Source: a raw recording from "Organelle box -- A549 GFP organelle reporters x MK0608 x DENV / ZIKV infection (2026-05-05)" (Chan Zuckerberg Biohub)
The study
Live A549 human lung adenocarcinoma cells carry one GFP organelle marker and one mCherry virus reporter. Wells combine the antiviral MK-0608, an inhibitor of viral genome replication, or its solvent DMSO with no infection or infection by dengue or Zika virus.

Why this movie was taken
It is one of 16 fields of the uninfected, 30 uM MK-0608 condition, within a collection that also has uninfected DMSO and Zika-infected DMSO wells. No virus was added here. Top left: GFP-SEC61B (endoplasmic reticulum). Top right: label-free phase, one plane. Bottom left: mCherry pAL17, a Zika translocation sensor; from general knowledge, such sensors are anchored in the endoplasmic reticulum and move to the nucleus when cut by the viral protease. Bottom right: merge, GFP green, mCherry magenta. Spinning-disk confocal, 0.353 µm per pixel; only 4 frames, at 0, 6, 12 and 18 h after the first. GFP is a maximum projection that may not span the whole cell depth. Fluorescence is shown with gamma 0.7 and fixed contrast, so the brightest parts can saturate; bleaching, drift and focus are uncorrected. Cells may move, divide or detach unseen between frames, and fields of one well may overlap.

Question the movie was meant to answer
In uninfected cells given MK-0608, what do the endoplasmic reticulum marker, the sensor and the cells look like over 18 h, and does anything change?

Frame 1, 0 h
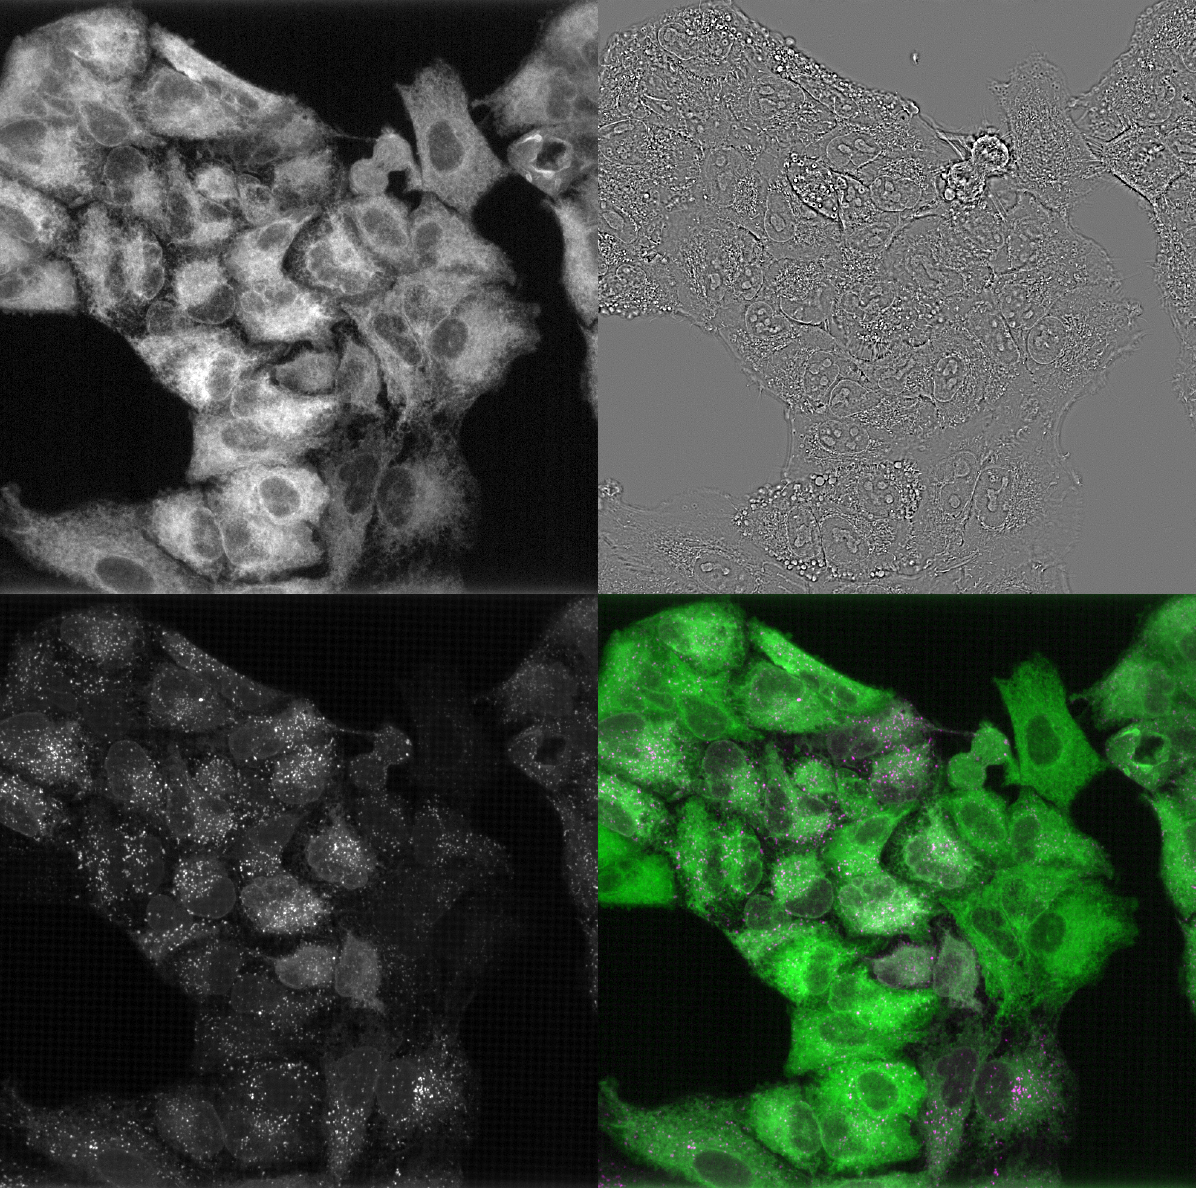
These A549 lung epithelial cells form a cohesive island with spread, protruding margins. SEC61B, a subunit of the translocon through which new proteins enter the endoplasmic reticulum (ER), marks that membrane: it is dense around nuclei, becomes a finer mesh toward the periphery, and rims many nuclei because the nuclear envelope is continuous with the ER. Flaviviruses replicate on this membrane, and in general NS2B-NS3 protease would free such an ER-anchored sensor to enter nuclei (a published design of this kind: PMC9640912). MK-0608, a nucleoside analogue, targets viral RNA synthesis, so without virus the experiment tests the resting state and any effect of the drug on the host.

At this first time point most cells look healthy, flat and attached, with clear nucleoli in phase. The sensor is uneven between cells: faint cytoplasmic and perinuclear signal plus many bright puncta, which might be aggregates or lysosomal cargo. Some nuclei carry weak signal, probably baseline leakage or out-of-focus light. Two small neighbouring cells show diffuse sensor and less SEC61B than the cells around them; their nuclei, clearest in one, are already dimmer than the cytoplasm. A few cells differ. A refractile rounded pair at the island edge could be dividing or dying. Across the narrow gap, one cell has both SEC61B and sensor cleared from its centre behind bright ER, probably mitosis, though a vacuole is possible. At least two adjacent sensor-rich cells have lobed or multiple nuclei, and some cells contain phase-dense vesicles. One frame cannot tie any of this to the drug.

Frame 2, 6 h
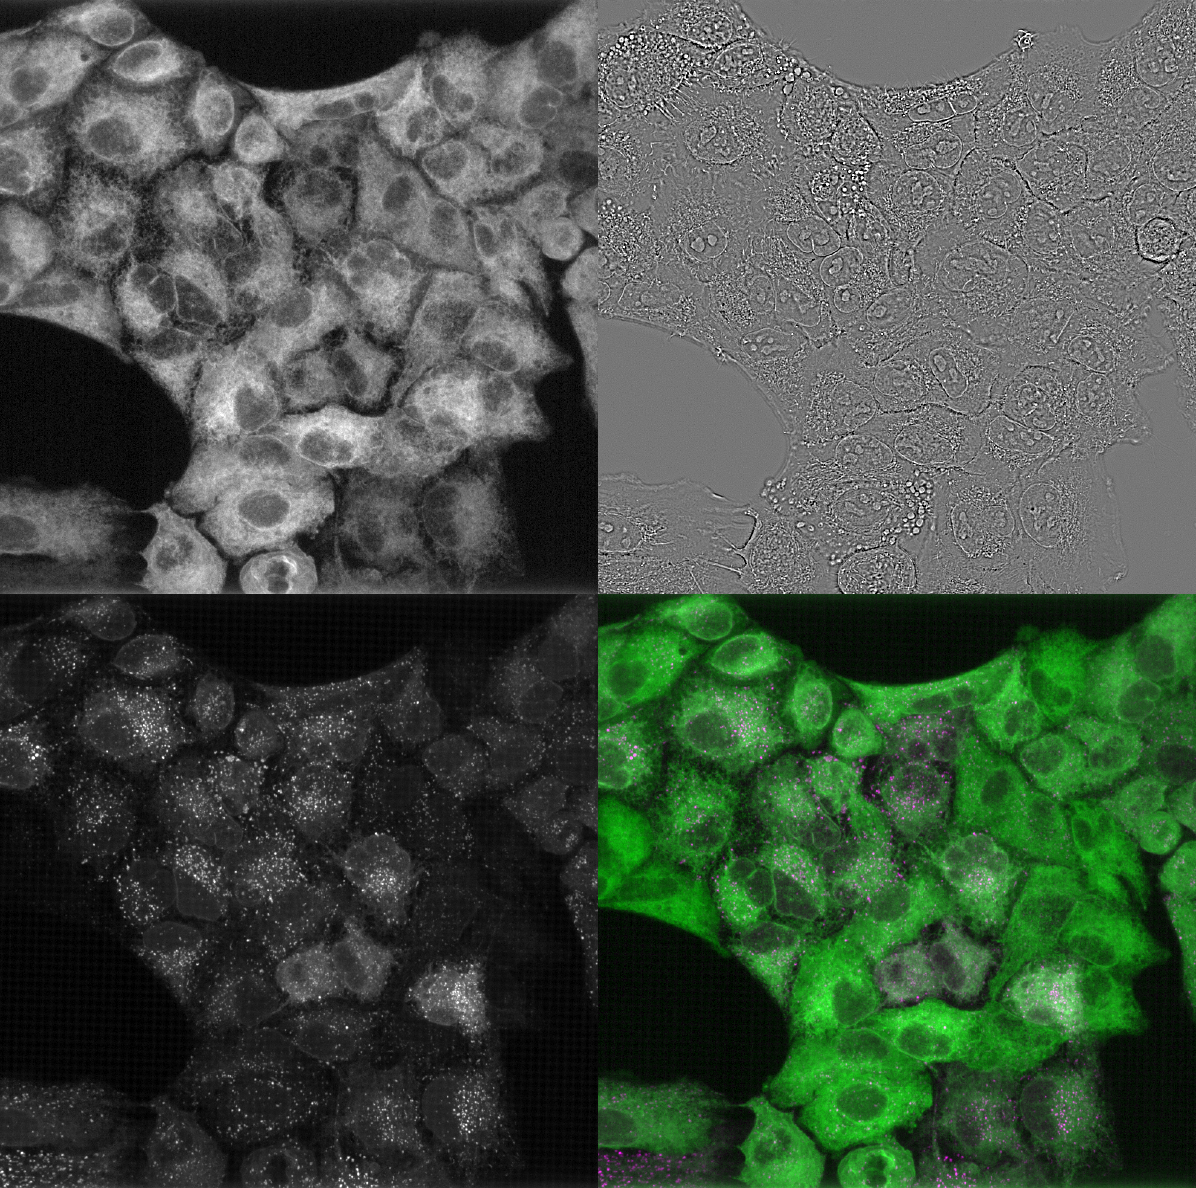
The epithelial sheet keeps migrating and probably proliferating with the drug present. Over 6 h the gap between the main island and its upper neighbours has closed, cell-free area falls from about 29% to 18% of the field, and cells along the upper free edge stretch into a smooth concave margin, probably under actomyosin tension. The refractile pair is no longer recognisable there; it may have respread or detached. The cell with the cleared centre across the gap is no longer recognisable either. Near the lower edge, a different, newly rounded cell has SEC61B membrane surrounding a cleared centre, suggesting mitosis, when ER is generally kept off the chromosomes. A second rounded, refractile cell, about 17 µm across, sits by the right margin and could be dividing or dying.

SEC61B elsewhere still forms perinuclear sheets, peripheral mesh and nuclear rims, so the ER shows no gross collapse. Sensor puncta persist at similar density, and one cell near the right margin now shows strong perinuclear signal, through movement or changed expression. The two diffuse-sensor neighbours have spread. One nucleus remains clearly darker than its cytoplasm and the other is unclear, so neither shows nuclear accumulation. Of the sensor-rich cells with lobed nuclei only one is now unmistakable, in a large nucleus of four or more lobes; the other has moved, changed or overlaps it.

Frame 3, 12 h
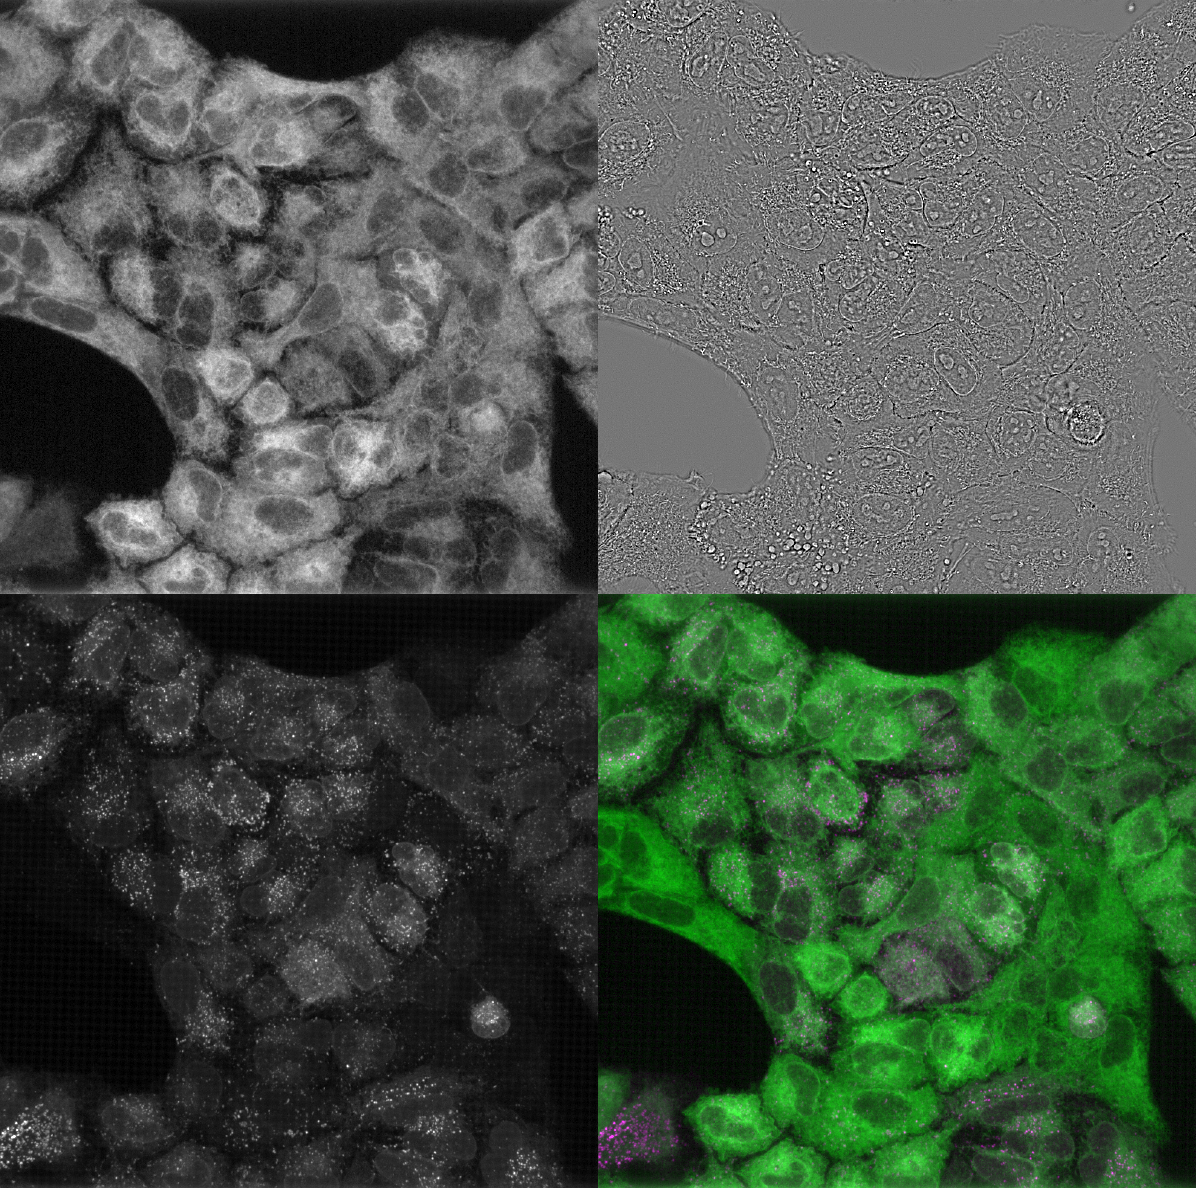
The sheet keeps expanding: cells have spread into the notch on the right and closed the lower part of the large cell-free gap, while a stretched cell with an elongated nucleus lines its concave edge. Cell-free area falls from about 18% to 14% of the field. The rounded, cleared-centre and refractile cells of 6 h are no longer recognisable. Two small, compact, SEC61B-bright neighbours beside the large gap are probably new daughters. Two adjacent sensor-rich cells have lobed or fragmented nuclear profiles. Since two such neighbours were already present at 0 h, they may simply be those cells, parted again; division of the one seen at 6 h remains possible. Six-hour gaps leave both lineages unproven.

Near the right margin, a small refractile cell, about 14 µm across, concentrates sensor and SEC61B. It may be the strongly labelled cell from 6 h, but it holds only about a quarter of that cell's summed sensor signal and is no brighter on average, so simple compaction does not explain it unless much of a rounded cell lies outside the imaged depth. A smooth, rimmed body like a nucleus beside its puncta, and debris-like material next to it, favour a shrinking cell over metaphase. Elsewhere the ER retains its mesh and nuclear rims, sensor remains mostly punctate, and the diffuse-sensor pair still shows no clear nuclear accumulation. Growth with isolated abnormalities argues against widespread acute toxicity, though not against subtler drug effects.

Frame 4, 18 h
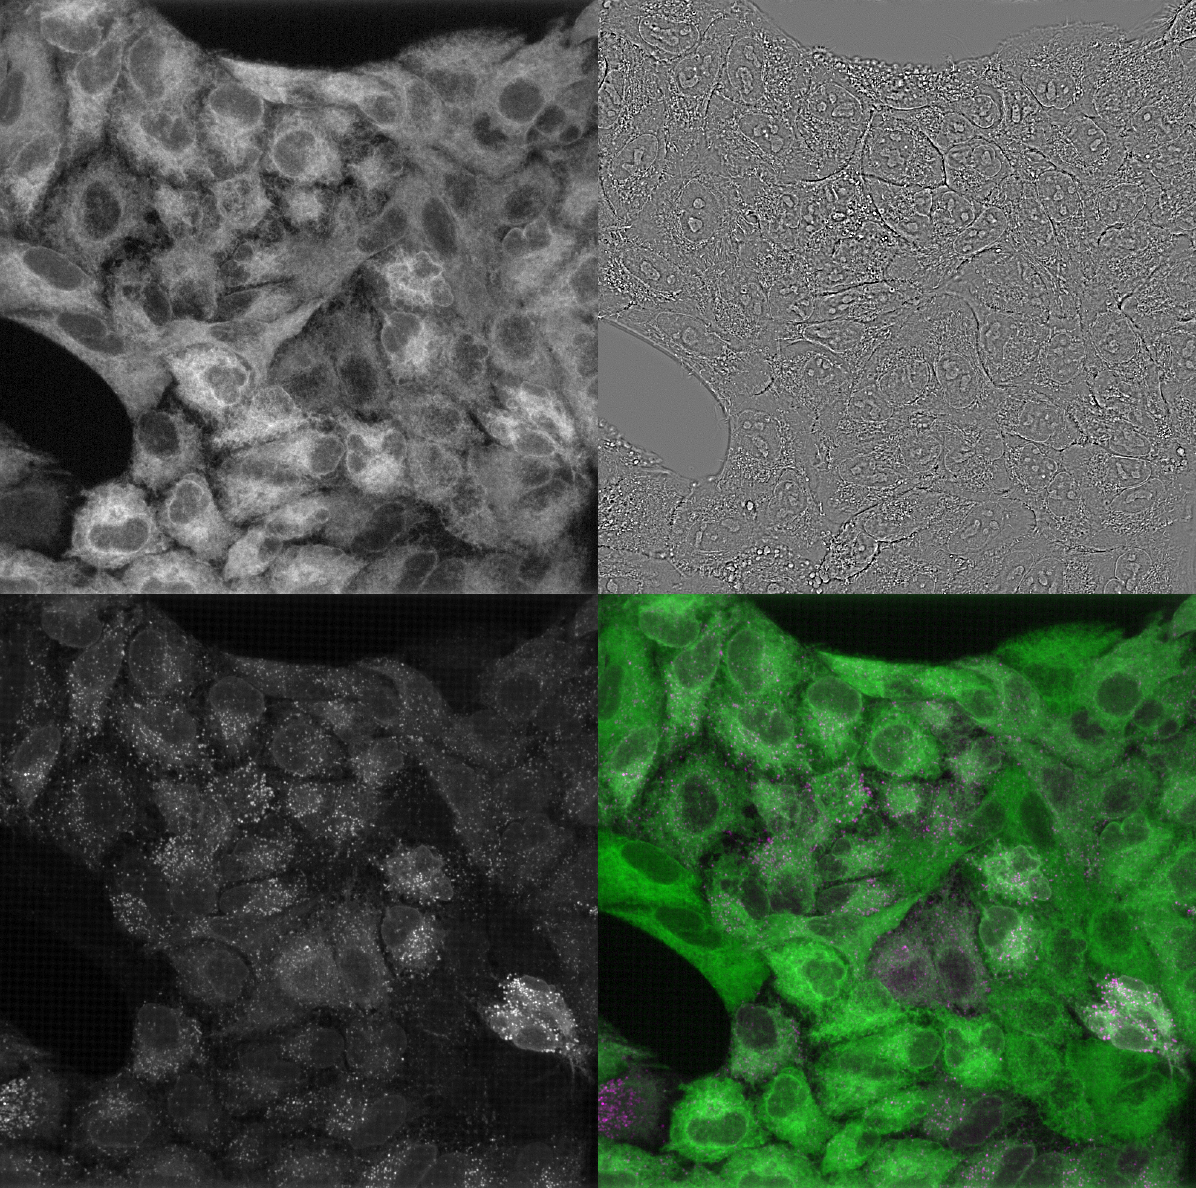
The epithelium continues to fill space: the large cell-free gap narrows by about a third behind its smooth concave edge, and cells now occupy the notch on the right, leaving about 9% of the field empty. The refractile cell near the right margin is gone. Close to its place lies a spread, SEC61B- and sensor-rich cell or pair, with at least two nuclear profiles and thin retraction-fibre-like spikes. It covers about five times the area and carries more than five times the summed sensor signal of the refractile cell, so respreading after mitosis is not the simplest reading. A strongly expressing cell or pair may have migrated in while the small cell detached or died, although a rounded cell sampled at only part of its depth could have hidden signal. Its sensor is concentrated in cytoplasm and puncta rather than filling nuclei.

The two compact cells beside the gap have probably flattened, as daughters would. The two sensor-rich cells with irregular nuclei persist, so their defect has not been rapidly lethal. The pair with diffuse sensor and low SEC61B has spread further, without convincing nuclear enrichment.

Over 18 h, ER mesh and nuclear rims persist and the sensor shows no field-wide nuclear shift, as expected without viral protease; in a Zika-infected field many nuclei fill with sensor over the same time. Lobed and multiple nuclei also appear in uninfected DMSO fields, so MK-0608 is not needed to produce them.

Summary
A549 cells form an epithelial sheet whose free edges advance by spreading, migration and probably division. SEC61B marks the endoplasmic reticulum (ER), including the nuclear envelope. The sensor is expected to stay anchored there unless a flavivirus protease cuts it, and no virus was added.

At 0 h the main island had open gaps, a refractile pair at its edge and, across the gap, one cell with a cleared centre that was probably in mitosis. By 6 h the island had joined its upper neighbours, forming a smooth concave margin that suggests contractile tension; another cell with a cleared, SEC61B-ringed centre was probably in mitosis, and a further cell had rounded by the right margin. By 12 h cells had filled much of the right notch, two compact cells looked like new daughters, and a small, sensor-rich refractile cell had appeared. By 18 h a spread, sensor-rich cell or pair lay near that spot, with over five times the sensor signal, so it is not clearly the same cell. Cell-free area fell from about 29% to 9%. ER mesh, nuclear rims and sensor puncta persisted throughout.

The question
Largely answered for this field. In all four frames SEC61B keeps its perinuclear sheets, peripheral mesh and nuclear rims; its mean signal within cells falls about 10%, no more than in three uninfected DMSO fields (about 10 to 14%), so no drug effect on the ER is evident. The sensor stays mainly cytoplasmic and punctate, differing strongly between cells, with a stable density of puncta. Weak signal over some nuclei, already present at 0 h, does not grow: in the few nuclei that could be outlined it stays below the surrounding cytoplasm on average, whereas in a Zika-infected field the same measure rises to several-fold above it by 18 h. What changes is the sheet: gaps close, and individual cells round up or respread. Gaps close about as readily as in DMSO (44 to 28%, 51 to 32% and 45 to 22% empty), and a second MK-0608 field goes from 45 to 16%. Widespread acute toxicity is therefore unlikely. Starting densities differ, only one well stands for each condition, and cells were not counted, so a mild effect on growth is not excluded; six-hour intervals leave divisions and deaths unproven.

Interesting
1. Some cells have lobed or fragmented nuclei. Two sensor-rich neighbours show this at 0 h, one is unmistakable at 6 h, and two are seen at 12 and 18 h; these may be the same two cells rather than products of a division. Similar nuclei occur in uninfected DMSO fields, so they are probably a background feature of these cells, perhaps from faulty chromosome segregation. The irregular nuclei are fairly clear, their lineage and any change in frequency under the drug are not. A DNA marker, imaging every few minutes and counts over all fields would test it.

2. Two adjacent cells keep diffuse sensor for 18 h while spreading, with SEC61B lower than their neighbours' and one nucleus darker than cytoplasm from 0 h. They may be sisters sharing a stable expression state, or may carry a sensor that is poorly anchored. Their persistence is fairly certain, the cause a guess. Sorting and regrowing such cells, then checking sensor integrity by western blot, would separate these.

3. Sensor puncta are about twice as bright as their surroundings, yet SEC61B there is only about 5% higher, and DMSO fields show the same. Because mCherry keeps its fluorescence in acidic, protease-rich lysosomes (PMC3931630), they may be lysosomal remnants of ER turnover, or aggregates; confidence is moderate. LysoTracker or LAMP1 labelling, and blocking autophagy, would test this.

